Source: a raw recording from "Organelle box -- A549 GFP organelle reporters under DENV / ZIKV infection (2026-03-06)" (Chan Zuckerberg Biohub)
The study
Live A549 human lung adenocarcinoma cells, each well carrying one GFP-tagged organelle marker, were imaged in 3D every 6 hours on a spinning-disk confocal, either uninfected (two replicate wells) or infected with Dengue or Zika virus. The collection allows organelle markers to be compared across these conditions.

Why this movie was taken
It is one of 17 uninfected control fields for the ATG101 marker (wells A4 and B4); this one is from well A4. Left panel: GFP-tagged ATG101, a marker for autophagosome formation sites, shown as a maximum projection that may not span the cells' whole depth, reduced in size, gamma 0.7, fixed contrast; the brightest parts can saturate. Right panel: label-free phase of the same field, one plane. No nuclear, membrane or infection channel is shown. Scale 0.353 µm per pixel. There are only 4 frames, at 0, 6, 12 and 18 h after the first frame, so cells can move, divide or detach unseen between frames. No correction for bleaching, drift or focus was added. The field was not chosen for what it shows and may be uneventful.

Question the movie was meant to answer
How do the ATG101-GFP signal and the cells look over 18 h without virus, as a baseline for the infected wells?

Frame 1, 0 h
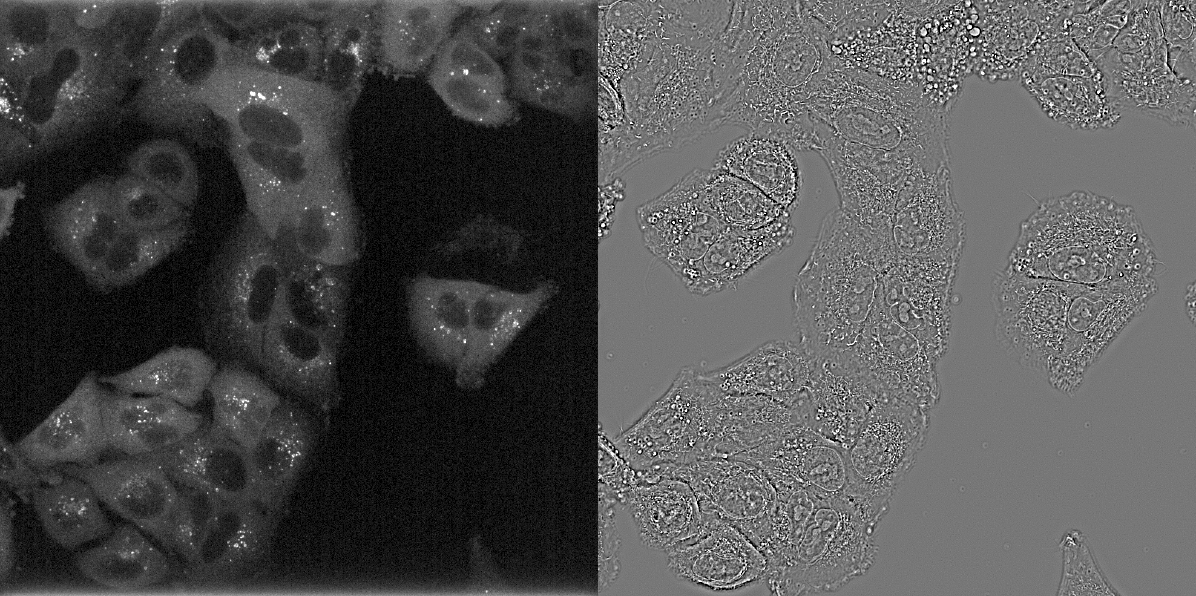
These are A549 lung epithelial cells growing as islands with free substrate between them, each carrying GFP on ATG101. In other work, ATG101 binds and stabilises ATG13 in the ULK1 complex, alongside ULK1 and FIP200; the complex is assembled whether or not cells are fed, and nutrient-sensing mTORC1 holds it inactive (PMC3330011). When released it gathers on the ER to start an autophagosome that later fuses with a lysosome. A diffuse signal therefore reports ATG101 not recruited to membranes, while puncta are candidate initiation sites. Dengue and Zika are known to exploit and remodel autophagy, so these uninfected cells set the baseline.

At the start most ATG101 is in the cytosolic pool and the nuclei are comparatively depleted, which fits low, basal autophagy in fed cells. Nearly every well-labelled cell also holds puncta, mostly clustered beside the nucleus. Since initiation sites usually last only minutes, the largest clusters may include ATG101 aggregates or autofluorescent lysosomes; one frame cannot separate these.

Expression varies: in the isolated group, one cell is plain in phase but almost lacks GFP, while the tissue below it is bright and has two adjacent nuclei, either a binucleate cell or two closely joined cells. Most cells are flat and spread with intact borders. A cluster along the upper island edge is packed with refractile granules or vacuoles, possibly stressed.

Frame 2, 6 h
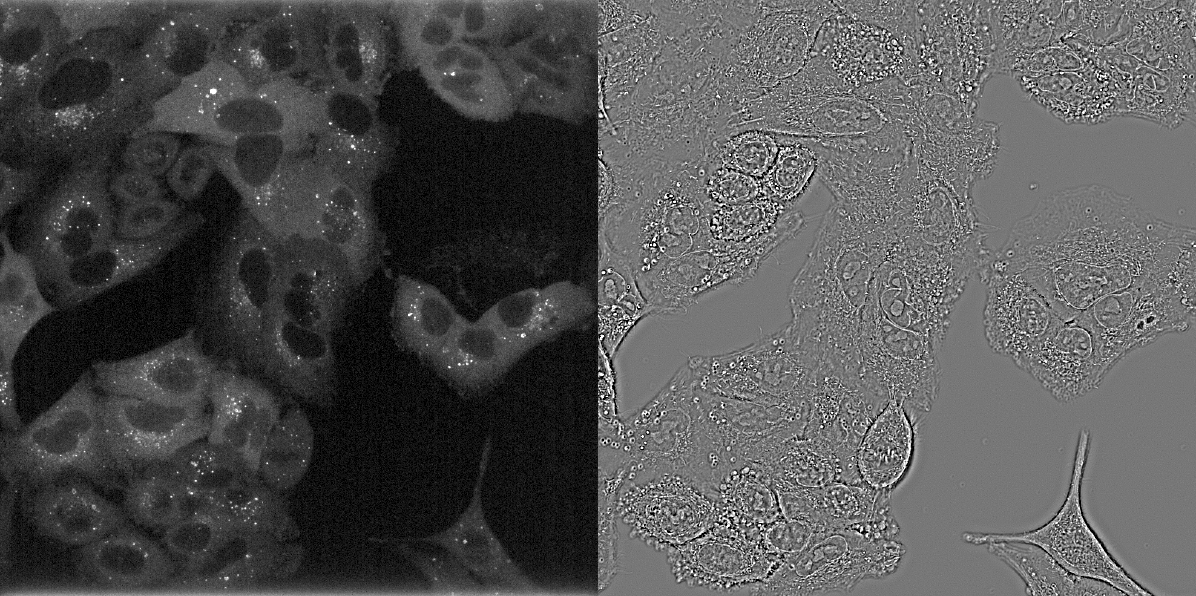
The uninfected cells are still growing and moving, with no field-wide build-up of ATG101 puncta. One cell at the lower island edge is caught in mitosis: it has rounded up on retraction fibres, and a band that excludes ATG101 crosses its middle, the aligned chromosomes of metaphase. With the nuclear envelope gone, ATG101 fills the rest of the cell, and the puncta are scattered through it. In other work new ATG13 initiation sites are repressed in mitosis (PMC7138195), so these surviving puncta are perhaps longer-lived bodies such as lysosomes or aggregates.

In the small group left of the central island, the two compact cells at 0 h are replaced by four clearly smaller ones, most simply because both divided unseen. The larger cells beside them spread, and the group now touches the island, narrowing the gap. The isolated group's GFP-bright tissue now has three nuclei instead of two, from division or a cell joining from the side; its weakly labelled neighbour remains weak, with its nucleus intact. A slender cell extends long processes over free substrate.

Elsewhere ATG101 stays mostly cytosolic with perinuclear puncta, consistent with continued basal autophagy. The brightest puncta are about a fifth sparser while the overall density is unchanged; flattening, focus or bleaching could do this. The refractile cells at the upper edge have moved apart but remain packed with granules, so stress is still possible.

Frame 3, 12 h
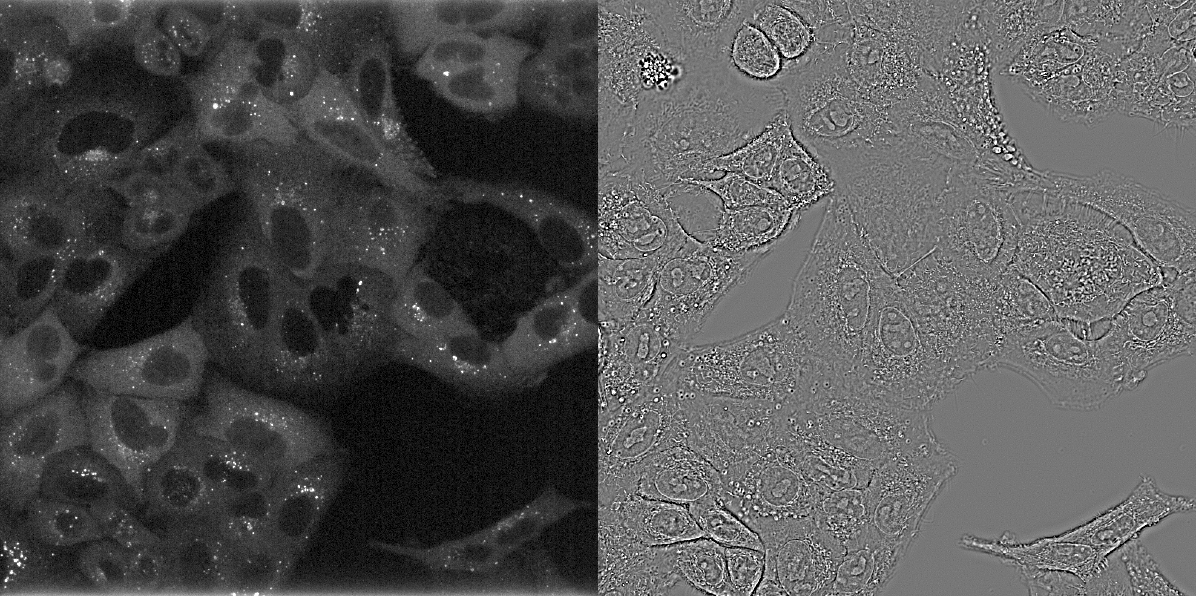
The uninfected cells are closing the free space by spreading and migrating: the central island has reached the isolated group, and continuous epithelium now joins them. The ATG101-poor gap inside that junction is not empty. It holds the weakly labelled cell, which is probably now in early mitosis: it has drawn in, leaving fine retraction fibres between itself and its brighter neighbours, its nuclear outline is gone and the centre is filled with coarse clumps like condensing chromosomes. Its faint ATG101, shut out of the nucleus at 6 h, is now as strong in the centre as around it, as expected once the nuclear envelope breaks down.

The metaphase cell at the lower edge is gone and flat cells occupy its place, so it has probably finished dividing, though its daughters cannot be picked out. Two small, rounded cells pressed together near the top are probably recent daughters, while a compact ball of dark granules nearby may be a dying cell or its debris. The four small cells have become angular and flatter, and some now hold faint juxtanuclear ATG101 clusters, probably as their endomembranes regroup after division.

Elsewhere ATG101 stays mostly cytosolic, consistent with basal autophagy. In the bright tissue bordering the upper gap, one large spot has sat beside the same two nuclei at 0, 6 and 12 h; if it is one object, that favours an aggregate or lysosome over a short-lived initiation site.

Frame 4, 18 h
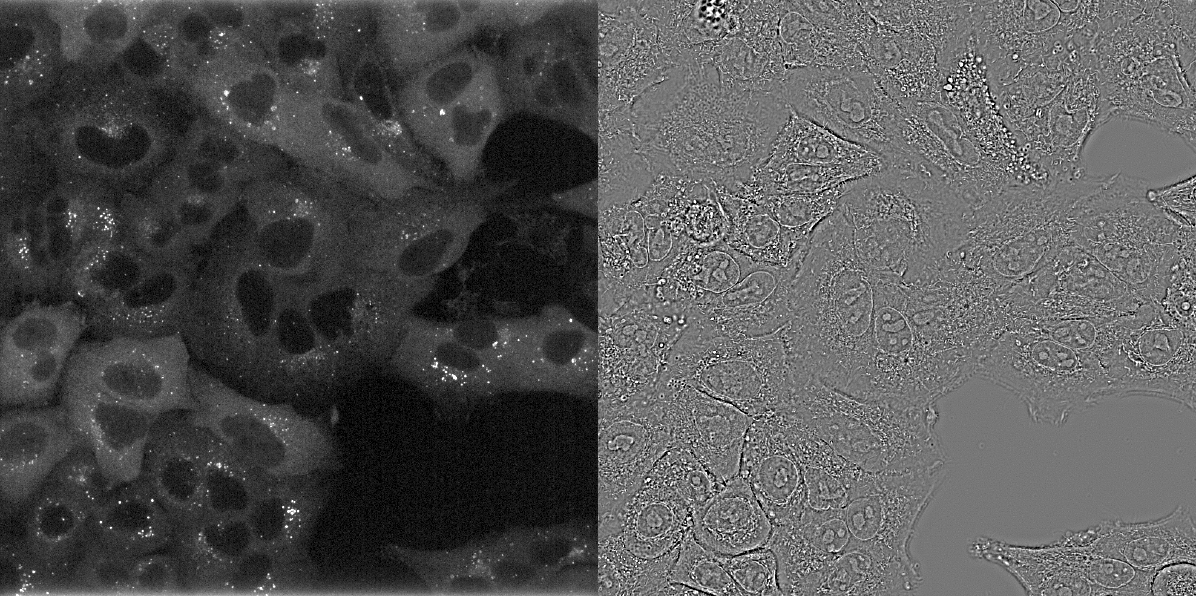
The uninfected cells have nearly finished joining up. Cells now cover about 86% of the field, against 63% at the start: spreading cells have filled the wedge between the central island and its left neighbours, and the upper gap has shrunk as its bordering cells advance. The rounded pair near the top has flattened into the layer, as expected of daughters re-adhering. The weakly labelled cell looked mitotic at 12 h; in its place lie two nuclei with a cell border between them, both in ATG101-poor cytoplasm and the lower one again excluding ATG101. It has therefore very probably divided, its daughters rebuilding their nuclei and keeping its low expression. Another cell has rounded up at the lower-right edge, so the culture is probably still proliferating.

ATG101 remains mostly cytosolic with juxtanuclear puncta. Their density is close to that at 0 h, about 150 per 10,000 square micrometres of cell area, a baseline of basal autophagy with large cell-to-cell differences. The bright tissue beside the upper gap again holds one large spot near its two nuclei, further favouring an aggregate or lysosome over a brief initiation site.

A granule-packed cell persists in the upper layer. Its ATG101 puncta gather in one cluster by the nucleus, while most of its granules have no matching spot, so the granules are probably lipid droplets or vacuoles, and stress remains possible. A compact granular ball lies near the top, about 29 micrometres from where one lay at 12 h; if it is the same, it is loose and more likely debris.

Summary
A549 cells keep ATG101 mostly in the cytosol, unrecruited to membranes. In other work, the ULK1 complex it belongs to is preassembled and held back by mTORC1 (PMC3330011), then gathers on the ER to start autophagosomes when that restraint eases. Here the diffuse pool dominates throughout, with puncta often beside the nucleus, consistent with low basal autophagy.

Meanwhile the epithelium fills its free space, from about 63% of the field at 0 h to 86% at 18 h, and its cells divide. By 6 h four small cells stand where two compact ones were, probably through unseen divisions, and a cell at the lower edge is in metaphase, with ATG101 excluded from its chromosome plate. By 12 h the central island has joined the isolated group, a rounded pair, probably recent daughters, sits near the top, and the weakly labelled cell appears to enter mitosis. By 18 h the pair has flattened, two nuclei with a border between them replace the weak cell, the wedge on the left is closed, and the upper gap is smaller, though free substrate remains at lower right. One compact granular ball, seen from 12 h, may be a dying cell or debris; there is no widespread loss.

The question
Partly answered. All four frames show the baseline appearance: diffuse ATG101, comparatively depleted interphase nuclei, variable perinuclear puncta and no field-wide rise over 18 h. Puncta density stays near 150 per 10,000 square micrometres of cell area (146 to 157), and three other uninfected fields show no sustained rise either (153 to 197). The cells spread, join and divide throughout. Differences between cells exceed any common trend, so infected wells need comparison by cell and across many fields, with rounded mitotic cells set apart because they lose nuclear exclusion without infection. Basal autophagy itself is inferred: 6 h sampling cannot follow initiation sites that usually last minutes, and ATG101 puncta do not measure flux. The brightest puncta dip at 6 h here and in two of the three other fields, then partly or fully recover, which suggests focus or cell shape more than steady bleaching. Such effects could hide a modest change, and crowding rises with time.

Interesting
1. A weakly labelled cell stays ATG101-poor from 0 to 12 h, loses its nuclear exclusion and outline at 12 h, and is replaced by two ATG101-poor nucleated areas with a border between them at 18 h. Low expression may be inherited through silencing or loss of the transgene. Low expression is clear and division very probable; the mechanism is unknown. Sort low cells, track divisions every few minutes, and measure transgene copies and GFP mRNA.

2. In the upper left, a cell with an indented nucleus at 12 and 18 h keeps an ATG101 cluster in the hollow, although hollow and cluster face opposite ways in the two frames. If it is one cell, nucleus and cluster turned together. The cluster may mark a centrosome or Golgi region that gathers endomembranes and dents the nucleus. Confidence is low, since cell identity is inferred. Image centrosome, Golgi, LAMP1 and FIP200 together, then depolymerise microtubules.

3. Granule-packed cells persist at the upper edge, one elongated at 12 and 18 h; most granules lack matching ATG101 puncta, which gather by the nucleus instead. They may store lipid or be vacuolated by stress. The granules are clear; their identity is uncertain. Stain for neutral lipid and LAMP1, with a viability dye.

